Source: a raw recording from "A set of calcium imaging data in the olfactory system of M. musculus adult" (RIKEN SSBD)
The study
In vivo two-photon GCaMP imaging at several stages of the adult mouse olfactory system, comparing activity during nasal airflow (natural breathing, artificial sniffing or continuous flow) and during odors at several dilutions.

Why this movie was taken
It is one trial of a series pairing acetophenone 1:100 or guaiacol 1:1000 with periodic or continuous airflow. This one is acetophenone with periodic airflow, one artificial sniff per 0.6 s; odor, dilution and airflow are inferred from labels (sniff period also from the series' signals). Another listed trial has the same caption. The tissue is olfactory bulb, mitral/tufted cells (dendrites in glomeruli, inferred); GCaMP variant not recorded. Both panels show the same 509 x 24 µm strip, 0.66 µm per pixel. Top, gray: fluorescence. Bottom: dF/F against the mean of 47-52 s, blurred 4 µm; black no change, red +30%, yellow +80%, white +150% or more, blue -25%, cyan -50%. Frames are 0.106 s apart, each the mean of 3 scans, covering 47.0-68.8 s of a 76 s recording. Stimulus times are not recorded; onset near 54 s is inferred from other trials sampled in the series. Motion and bleaching are uncorrected; detector offset is not subtracted.

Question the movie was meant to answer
Does fluorescence in this strip change with the sniff cycle or around the inferred odor time, and if so where, when and in which direction?

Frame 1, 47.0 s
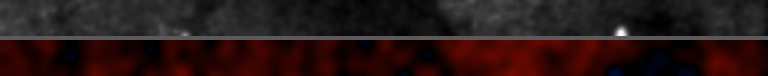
The strip probably crosses several glomeruli of the olfactory bulb, where axons of sensory neurons sharing one odorant receptor excite the dendritic tufts of mitral and tufted cells, while periglomerular and short-axon cells regulate that transfer. GCaMP in the mitral/tufted cells reports calcium entering those dendrites during synaptic drive and spiking, with a lag that smooths fast events. Broad patches of brighter neuropil, separated by dimmer gaps, fit dendritic tufts in neighbouring glomeruli, though their borders are uncertain here. One compact, very bright body about 8 µm across, cut by the strip's edge, could be a cell body or a thick process.

Artificial sniffs every 0.6 s pull air across the epithelium. In other work airflow alone can drive sensory neurons, partly mechanically, so the bulb may follow each sniff before acetophenone arrives, near 54 s by inference. Odor could then add excitation in some glomeruli and inhibition in others.

At this pre-odor moment calcium is slightly above its baseline mean in most of the neuropil, most evenly in one brighter patch roughly 100 µm wide, while dim tissue around the bright body sits at or just below baseline. That patch may be near a sniff-driven peak, but bleaching or slow drift could do the same; one frame cannot show rhythm.

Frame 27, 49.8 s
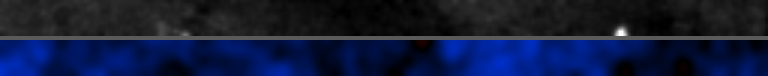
Before any odor is due, the mitral/tufted dendrites are already cycling their calcium with the sniff. From slight highs near 47.1 s, most neuropil falls to about 5-15% below baseline at 47.4 and 48.0 s, with the roughly 100 µm bright patch reaching almost -20%. It peaks at 48.3 s and again at 48.9 s, with another trough between them, and is back in a trough at 49.8 s. Folded on the 0.6 s period, these troughs share nearly the same phase, as do the moderate highs at 47.0 and 48.8 s. This makes sniff-locked drive likely and argues against bleaching or slow drift, which I had left open. Probably each airflow pulse excites sensory axons, and dendritic calcium clears between pulses.

The bright patch swings strongly, dim gaps less. At 49.3 s another patch is above baseline while most of the strip is slightly below, so glomeruli may differ in phase, though one instance is weak evidence. The compact bright body holds its place and barely cycles, making large lateral movement unlikely; focal motion remains possible.

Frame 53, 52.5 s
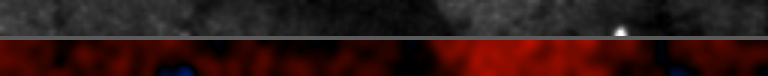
Mitral/tufted dendrites are still following the artificial sniffs, with no sign yet of a response beyond airflow. Folded on 0.6 s, the samples trace one cycle: calcium is lowest at 49.8 and 51.6 s, near baseline about 0.1 s later in phase (51.1 s), highest near 0.3 s (50.7 and 52.5 s), and low again by 0.5 s (52.1 s). Each sniff therefore probably loads the dendrites within about 0.3 s and calcium largely clears before the next. The roughly 100 µm patch swings most, about 20% either side of baseline, and ends sharply at a weakly cycling gap, as expected if one glomerulus receives stronger airflow-driven input.

At 51.1 s, the same phase as 49.3 s, no separate patch stands out clearly, so that patch's earlier lead does not repeat. The end beyond the bright body, however, trails the large patch by about 0.04 s across these sniffs, a small latency difference that probably reflects its own sensory input. Small bright spots at the strip's edge dip slightly at 52.5 s, but they do not dip at every neuropil peak, so sniff-locked inhibition is unsupported and slight tissue motion is the likelier cause.

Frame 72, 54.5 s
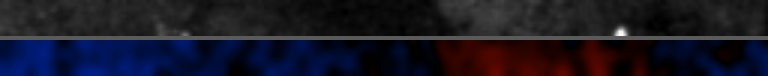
Mitral/tufted dendrites in the roughly 100 µm patch may be starting to depart from the sniff rhythm. Until 54.2 s the strip mostly keeps its cycle: low at 52.8 s, high at 53.1 s, moderately high at 53.6 s, low at 53.9 s, high again at 54.2 s. At 54.5 s, the phase at which the patch was below baseline at 53.9 s, its calcium is instead about 5-10% above, while most neuropil elsewhere has fallen as usual. The excess starts at the patch's sharp border and continues to around the bright body, which itself is steady; this regional pattern argues against whole-strip drift.

Acetophenone, due near 54 s by inference, could be adding or prolonging sensory input to one glomerulus. A later or longer airflow response in this one sniff is also possible, so the next troughs must decide.

The strip's end beyond the bright body still trails the patch by about 0.04 s through these sniffs, as it did earlier, so its small latency difference is repeatable.

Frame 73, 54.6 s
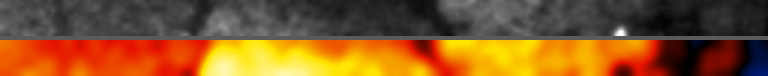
Mitral/tufted dendrites across most of the strip load with calcium within about 0.1 s, far beyond anything the sniffs produced. This comes at the phase that was the trough at 49.8 and 51.6 s, so it is not an ordinary airflow peak. Most likely the first odor-laden sniff has delivered acetophenone, and synchronous sensory input drives bursts of spikes and synaptic calcium entry.

The response differs by territory. The patch that was rising at 54.5 s reaches roughly +60-80%; the neighbouring neuropil, flat or below baseline then, overtakes it at about +80-130%. The far territory beyond that rises about 30-50%. Weaker rises in the gaps suggest separate glomeruli with different odor sensitivity and latency, so my one-glomerulus reading was too narrow.

The bright body changes little and the strip's end beyond it stays near or below baseline, arguing against stray light or whole-strip motion. Whether that end is inhibited or simply undriven is unresolved.

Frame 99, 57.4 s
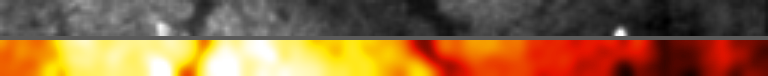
Mitral/tufted dendrites have settled into an odor response still paced by sniffing, with calcium rising and falling each cycle above a raised floor. The territory beside the roughly 100 µm patch fills to +150% or more with every sniff from 54.7 s, while its troughs deepen from about +110% at 55.1 s to +70% at 56.9 s. Probably each sniff re-excites the sensory axons before dendritic calcium clears.

Its neighbour farther from the patch, which contains the second compact body, lagged at 54.6 s but also reaches +150% by 54.8 s and then swings down to about +45% between sniffs. Across sniffs it peaks about 0.07 s after the patch, and the patch itself now peaks nearly 0.1 s earlier in the sniff than before odor, so acetophenone shifts timing as well as size.

The two ends of the strip respond mainly to the first odor sniff. The end beyond the bright body rises to almost +60% at 54.9 s, so at 54.6 s it was late rather than inhibited, then peaks at only about +20-30%. The opposite end passes +150% at 54.8 s, then peaks near +50-75%. Rapid sensory adaptation or recruited local inhibition could cause this drop.

The second compact body brightens at the strip's edge and stays high through the neuropil trough, probably a soma or thick dendrite clearing calcium slowly, though slight motion could add.

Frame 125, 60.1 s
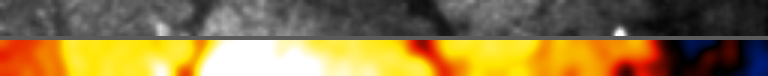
Mitral/tufted dendrites hold a stable odor rhythm: calcium refills quickly with each sniff and drains more slowly. Folded on 0.6 s, the activated territories are lowest at 58.7 s, already high about 0.2 s later in phase (58.3 and 60.1 s), strongest at 57.8 s, and part-drained at 57.4 and 59.2 s. Those two same-phase pairs differ little, so adaptation is slight here. Even the trough stays about +35-70% in the two strongly activated territories, probably because calcium clearance lags renewed input, while the roughly 100 µm patch and the strip's end farthest from it fall almost to baseline.

The patch peaks first, the neuropil beside it about 0.02-0.03 s later and the farther territories about 0.07 s later. The end beyond the bright body runs later still, by about 0.15 s: it is at baseline at 58.3 and 60.1 s, when the patch is full, and about +18% at 57.4, 59.2 and 59.7 s. Its peak follows the patch's in every cycle and its dips reach only about baseline, which fits late excitation better than sniff-locked inhibition. Its peaks are now steady near +15-20%, so most of its adaptation was over within the first few odor sniffs. The second compact body again stays high through the trough.

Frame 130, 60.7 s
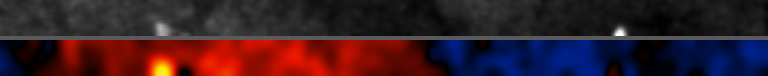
Mitral/tufted dendrites complete one more odor-driven cycle, but the next refill fails to appear. At 60.7 s, close to the sniff phase at which calcium was already climbing at 54.6 s and high at 60.1 s, every territory is still draining. The strongly odor-activated territories are down to about +15-25%, and the roughly 100 µm patch is about 10% below baseline, no deeper than its pre-odor troughs. Probably acetophenone has left the airstream, so sensory drive drops while dendritic calcium clears. A single delayed or weak sniff is also possible, and later cycles must decide.

The last cycle resolves the order: the patch is already falling by 60.2 s, its far neighbour peaks at 60.2 s, and the end beyond the bright body rises to about +16% at 60.3 s before falling too. That favors late excitation over sniff-locked inhibition there. The second compact body remains near +80-95%, consistent with slow calcium clearance.

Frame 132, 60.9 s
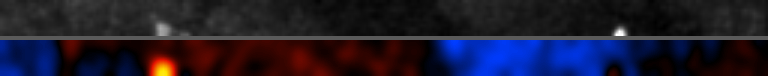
Mitral/tufted dendrites in the odor-driven territories keep draining where a sniff should have refilled them, so there the airflow response is missing as well as the odor response. At 60.9 s, the phase of the pre-odor peaks at 50.7 and 52.5 s, the roughly 100 µm patch has sunk to about 20-25% below baseline, at or just beyond its pre-odor troughs. The neuropil beside it falls to about +5-10%, its farther neighbour to baseline, and the strip's opposite end to -10%.

The end beyond the bright body, by contrast, climbs from about -8% to just above baseline on time for a sniff. Its rise is small, but it suggests that the air pulse still arrives and makes a skipped sniff less likely. Acetophenone leaving would remove only the odor drive, so the missing response in the patch probably reflects adapted sensory neurons or lingering periglomerular or granule-cell inhibition; this cycle cannot separate them.

The second compact body still holds near +80%, consistent with slow clearance or continued firing.

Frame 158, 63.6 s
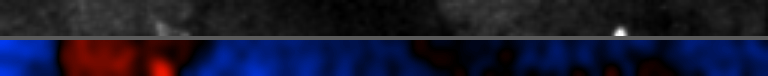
The mitral/tufted dendrites regain their sniff drive after a brief post-odor depression, unequally across territories. The roughly 100 µm patch sinks to almost 30% below baseline at 61.2-61.8 s and barely reacts to two sniffs, near 60.9 and 61.5 s. Those sniffs did arrive: the end beyond the bright body swings at 61.5 s from about -9% to +12%, its full pre-odor size, and the strip's opposite end gives a smaller swing in time with it. The depression is therefore local, from adapted sensory neurons or lingering inhibition, and a skipped sniff cannot explain it.

The patch answers the next sniff abruptly. It jumps to +24% at 62.0 s, then peaks near +50% at 62.7 s and +60% at 63.2 s, and is near baseline at the 63.6 s trough. Its pre-odor peaks reached only about +20%, and even the first returning swing exceeds the pre-odor swing, so this is a rebound. Recovering sensory neurons, residual odor or disinhibition could each contribute.

The territory around the second compact body starts recovering by 61.5 s and peaks near +25%, while the most odor-activated neuropil between it and the patch stays about 5-13% below baseline, or nearer -5% close to the patch, and hardly cycles. The second body declines from about +80% to +30%, supporting slow clearance. The end beyond the bright body keeps its ordinary pre-odor-sized cycle and does not join the rebound.

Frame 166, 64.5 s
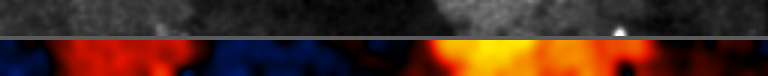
Mitral/tufted dendrites in the roughly 100 µm patch now follow each sniff more strongly than before odor, and the growth of the rebound is levelling off. Calcium climbs from near baseline at 63.6 s to about +50% at 63.7 s and +70% at 63.8 s, drains to near baseline by 64.1 s, then reaches about +70% again at 64.5 s, locally +80%, against pre-odor peaks near +20%. Residual acetophenone should fade, so a sustained response makes it less likely. Stronger airflow is also unlikely as the whole cause, because the other territories swing no more than they did before odor. Recovering sensory neurons or disinhibition specific to this patch fit better. The fast refill and near-complete drain suggest brief synchronous drive, not a sustained calcium plateau.

The neuropil between this patch and the second compact body cycles only weakly, mostly about 5-12% below baseline and shallower near the patch, so its post-odor depression persists despite working sniffs. The territory around that body cycles with roughly its pre-odor swing, up to about +25%. The end beyond the bright body turns slightly positive only around 63.9 and 64.5 s, trailing the patch by about 0.04-0.05 s, close to its pre-odor lag.

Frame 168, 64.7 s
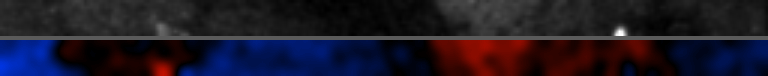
Mitral/tufted dendrites unload calcium across nearly the whole strip as this sniff ends. In the roughly 100 µm patch, calcium falls from about +70% through +40% at 64.6 s to +12% at 64.7 s, while the part nearer the bright body is almost at baseline. This rapid drain argues against a lasting plateau and fits brief synchronous input that ends within the sniff. Zero here is the mean of pre-odor sniffing, not resting calcium, so the decay is probably heading for a floor below it.

The previously odor-activated neuropil beside the patch slips from about -5% to -10%, no deeper than its pre-odor troughs. Its post-odor depression therefore looks more like missing sniff-driven peaks than a lowered floor, though weakened input and local inhibition both remain possible.

The second compact body, now near +25%, stays above surrounding neuropil that falls almost to baseline, again suggesting slower clearance. The end beyond the bright body turns negative only at 64.7 s.

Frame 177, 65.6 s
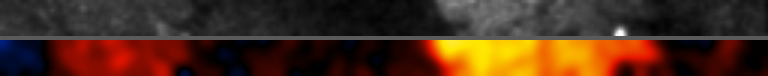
Mitral/tufted dendrites in the roughly 100 µm patch have settled into a strong, repeatable sniff rhythm. Calcium bottoms near baseline at 64.8 s, reaches about +70%, locally +80%, by 65.0 s, drains through about +30% at 65.2 s to +5-10% at 65.3 s, and returns to about +70% at 65.6 s. Peaks match 64.5 s, so the rebound has probably plateaued. Troughs stop at or above baseline, not at the pre-odor floor near -20%, probably because larger calcium loads do not fully clear. Trough to peak, the swing is about twice its pre-odor size. Stronger sensory input or disinhibition could sustain this; stronger airflow alone would be expected to enlarge the other territories too, and it does not.

The previously odor-activated neuropil still falls to about -10%, but its peaks now reach baseline and slightly exceed it, suggesting that adaptation or inhibition is lifting. The territory around the second compact body peaks near +20%. The end beyond the bright body turns weakly positive with each patch peak or one frame after it; its lag of about 0.03-0.04 s is like that before odor, so the long delay seen during acetophenone has gone.

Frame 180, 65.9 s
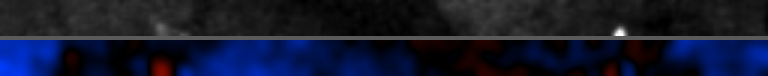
Mitral/tufted dendrites in the roughly 100 µm patch unload their rebound calcium within about 0.3 s, so sniff drive ends well before the next inhalation. From about +70% at 65.6 s the patch falls to +50%, then about +20%, then baseline at 65.9 s, with its part near the bright body slightly below. The fall barely slows on the way, as expected if baseline lies above resting calcium or input tapers off rather than stopping abruptly. Pumps, exchangers and the indicator's own unbinding probably set this pace.

This trough is slightly lower than the one at 65.3 s, so calcium is not building up from sniff to sniff, and the larger load only partly explains the raised floor.

The previously odor-activated neuropil returns to about -5 to -10%, and the end beyond the bright body falls to -10% with it, so the draining is shared. The second compact body has itself declined to about +15%, still above surroundings at baseline, consistent with slower clearance.

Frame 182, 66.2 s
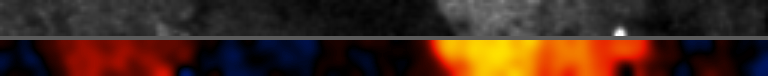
Mitral/tufted dendrites in the roughly 100 µm patch take the next sniff on schedule. Calcium climbs from baseline at 65.9 s to about +25% at 66.0 s and +70% at 66.2 s, again about 0.6 s after the previous peak. Peaks at 65.0, 65.6 and 66.2 s are about equal, which strengthens the case for a plateaued rebound. Loading within about 0.2 s, faster than the drain, fits a synchronous burst of sensory input followed by slower clearance. The bright body stays near its baseline while the neuropil around it rises, so a whole-field brightness change is unlikely.

Recruitment is slightly staggered. The territory around the second compact body is about halfway up at 66.0 s, near +8%, and reaches +18% at 66.2 s, whereas the most odor-activated neuropil and the end beyond the bright body are still about 8-12% below baseline, nearing it only at 66.2 s. A lag of a few hundredths of a second would be enough, and weaker drive from a lower floor could also look late.

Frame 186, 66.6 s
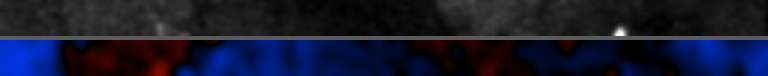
Mitral/tufted dendrites finish another rebound cycle. The roughly 100 µm patch holds its peak of about +70%, locally +80%, through 66.3 s, then drains through about +40% and +13% to near baseline at 66.6 s. Peak height and trough again match the previous cycle, so calcium is not accumulating. This frame falls just before the phase at which refilling showed at 66.0 s, so the next load is not yet due.

The most odor-activated neuropil and the end beyond the bright body reach baseline only around 66.3 s, then fall to about -10%. Their small peaks overlap the patch's plateau, so any lag there is well under 0.1 s.

The territory around the second compact body edges up by a few percent from baseline, probably the start of its refill, though close to flicker. Beyond it, the strip's opposite end drops to about -20%, with an abrupt border that suggests a separate glomerulus. Its swing per sniff is nearly what it was before odor, around a lower mean, so its dendrites are still driven but drain to a lower floor.

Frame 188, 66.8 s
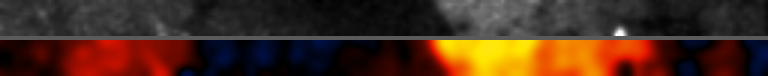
Mitral/tufted dendrites take another sniff on schedule, and nearly every territory loads calcium together. The roughly 100 µm patch climbs from near baseline to about +45% at 66.7 s and +70% at 66.8 s, locally +80%, 0.6 s after its last peak. Its part near the bright body reaches only about +55%, perhaps because fewer active dendrites lie there, while the body itself stays steady.

The territory around the second compact body rises from about +4% to +20%. The strip's opposite end gains more, from roughly -20% to just above baseline, confirming that each sniff still drives it from a lower floor.

The most odor-activated neuropil has so far risen only from about -10% to just below baseline, with no rebound. Neighbouring glomeruli thus probably differ in sensory recovery or local inhibition; a stronger airflow would not by itself single out one patch.

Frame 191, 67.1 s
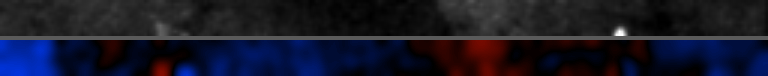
Mitral/tufted dendrites finish this sniff cycle in a slightly staggered order. The roughly 100 µm patch is still above +60% at 66.9 s, then drains through about +30% to +6%. The strip's opposite end peaks in the same frame as the patch, then falls through baseline to about -18% by 67.1 s; it looks earlier mainly because it starts from a lower peak. The most odor-activated neuropil is still gaining at 66.9 s, edging about 4% above baseline before falling to about -8%. Over these rebound cycles it trails the patch by about 0.04 s, perhaps from differing sensory latency or local inhibition.

Its peaks now reach slightly above the pre-odor mean, so its depression is probably lifting, without the patch's rebound.

The second compact body is down to about +15% while a spot beside it sits near -20%. The spot has dimmed gradually as the tissue shifted by about half a micrometre, so displacement probably explains the dip. The body's long decline after odor is much larger, and slow clearance still fits it.

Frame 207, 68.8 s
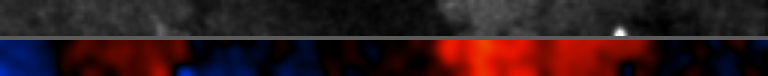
Mitral/tufted dendrites in the roughly 100 µm patch keep their strong sniff rhythm through the end of the sampled period. Calcium peaks near +70% at 67.4, 68.0 and 68.6 s, drains to about +20% at 67.6 s and +12% at 68.3 s, and has fallen again to about +30% at 68.8 s. With no clear growth or decay, the rebound has outlasted the odor response by several seconds. That favors a lasting gain change, by sensory recovery or disinhibition. Stronger airflow alone is unlikely, because the other territories swing about as much as before odor or slightly less.

The order of drive is only slightly staggered: the strip's opposite end cycles together with the patch, whereas the most odor-activated neuropil and the end beyond the bright body trail by about 0.04 s. That neuropil has no rebound, but its peaks at 68.1 s reach about +7-9%, close to their pre-odor height, so its depression has largely lifted.

The dip beside the second compact body persists through every sniff phase, strengthening the displacement reading.

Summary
Sensory axons excite mitral/tufted dendrites in glomeruli, and GCaMP reports the resulting calcium. Before odor (47.0-54.3 s), most neuropil loaded and drained calcium with each 0.6 s sniff, about 20% either side of baseline in the roughly 100 µm patch. From 54.5-54.6 s calcium rose far beyond this, probably because acetophenone arrived: neighbouring territories reached +150% or more with each sniff, while the patch rose to about +80-90% and peaked earlier in each sniff than the rest and than before odor. Both ends of the strip responded mainly to the first odor sniff. Sniffs paced this response until about 60.3 s, when the refill failed. The patch sank to almost -30% and barely followed two sniffs that still drove the end beyond the bright body, then rebounded from 62.0 s to sniff-locked peaks near +70% (locally +80%) from 63.8 s to the end. The most odor-activated neuropil instead nearly stopped cycling, then regained about its pre-odor peaks by 68 s. Probably neighbouring glomeruli differ in odor sensitivity, sensory adaptation and local inhibition, so one odor pulse left them with different airflow responses.

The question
Yes: fluorescence follows the sniff cycle and changes around the inferred odor time. Sniff locking is clear, with repeated pre-odor troughs (49.8, 51.6 s) and peaks (50.7, 52.5 s), and post-odor peaks at 65.0, 65.6 and 66.2 s. The same strip under continuous airflow lacks this pre-odor rhythm, which supports airflow pulses as its source. The odor-time change is mainly upward, beginning at 54.5-54.6 s, strongest in territories beside the patch and weak beyond the bright body. Decreases follow at 60.7-61.8 s, then the patch alone rebounds strongly (66.2, 68.8 s). The movie answers where, when and in which direction clearly, but the cause only partly: stimulus and airflow times are unrecorded, glomerular borders are inferred, and heights above +150% are not resolved.

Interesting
1. The patch's sniff swing ends about twice its pre-odor size, with peaks roughly four times as high above baseline, although odor drove it less than its neighbours. The rebound recurs in the other acetophenone trial and in a guaiacol trial with periodic airflow. With continuous airflow the post-odor depression occurs, but no sniff-paced rebound follows. Other territories do not swing more, so stronger airflow is an unlikely sole cause; disinhibition or a sensory gain change remain. I am confident of the change, not the cause. Record airflow, include blank trials, and image sensory axon terminals alongside the dendrites.

2. The most odor-activated neuropil loses its sniff peaks while its floor stays near pre-odor troughs (63.6-64.7 s), then largely recovers. This suggests receptor adaptation or lingering inhibition rather than a lasting calcium drop. After much longer odor exposure, in other work, habituation of glomerular responses arose mostly in the sensory neurons [PMC4585128]. Confidence is moderate. Vary odor duration and dilution, and block GABA receptors locally.

3. Odor changes timing within the sniff. Before odor nearly all territories peak together, with only the end beyond the bright body about 0.04 s late. During odor the patch advances by nearly 0.1 s, leaving its farther neighbours about 0.07 s and that end about 0.15 s behind; afterwards the spread shrinks to about 0.04 s. Diverse mitral/tufted latencies after inhalation, beyond those of sensory input, are known from other work [PMC6597857]. Confidence is good for the odor period and moderate for the smaller lags, which are below one frame and rest on many sniffs. Image faster and compare sensory terminals with dendrites.

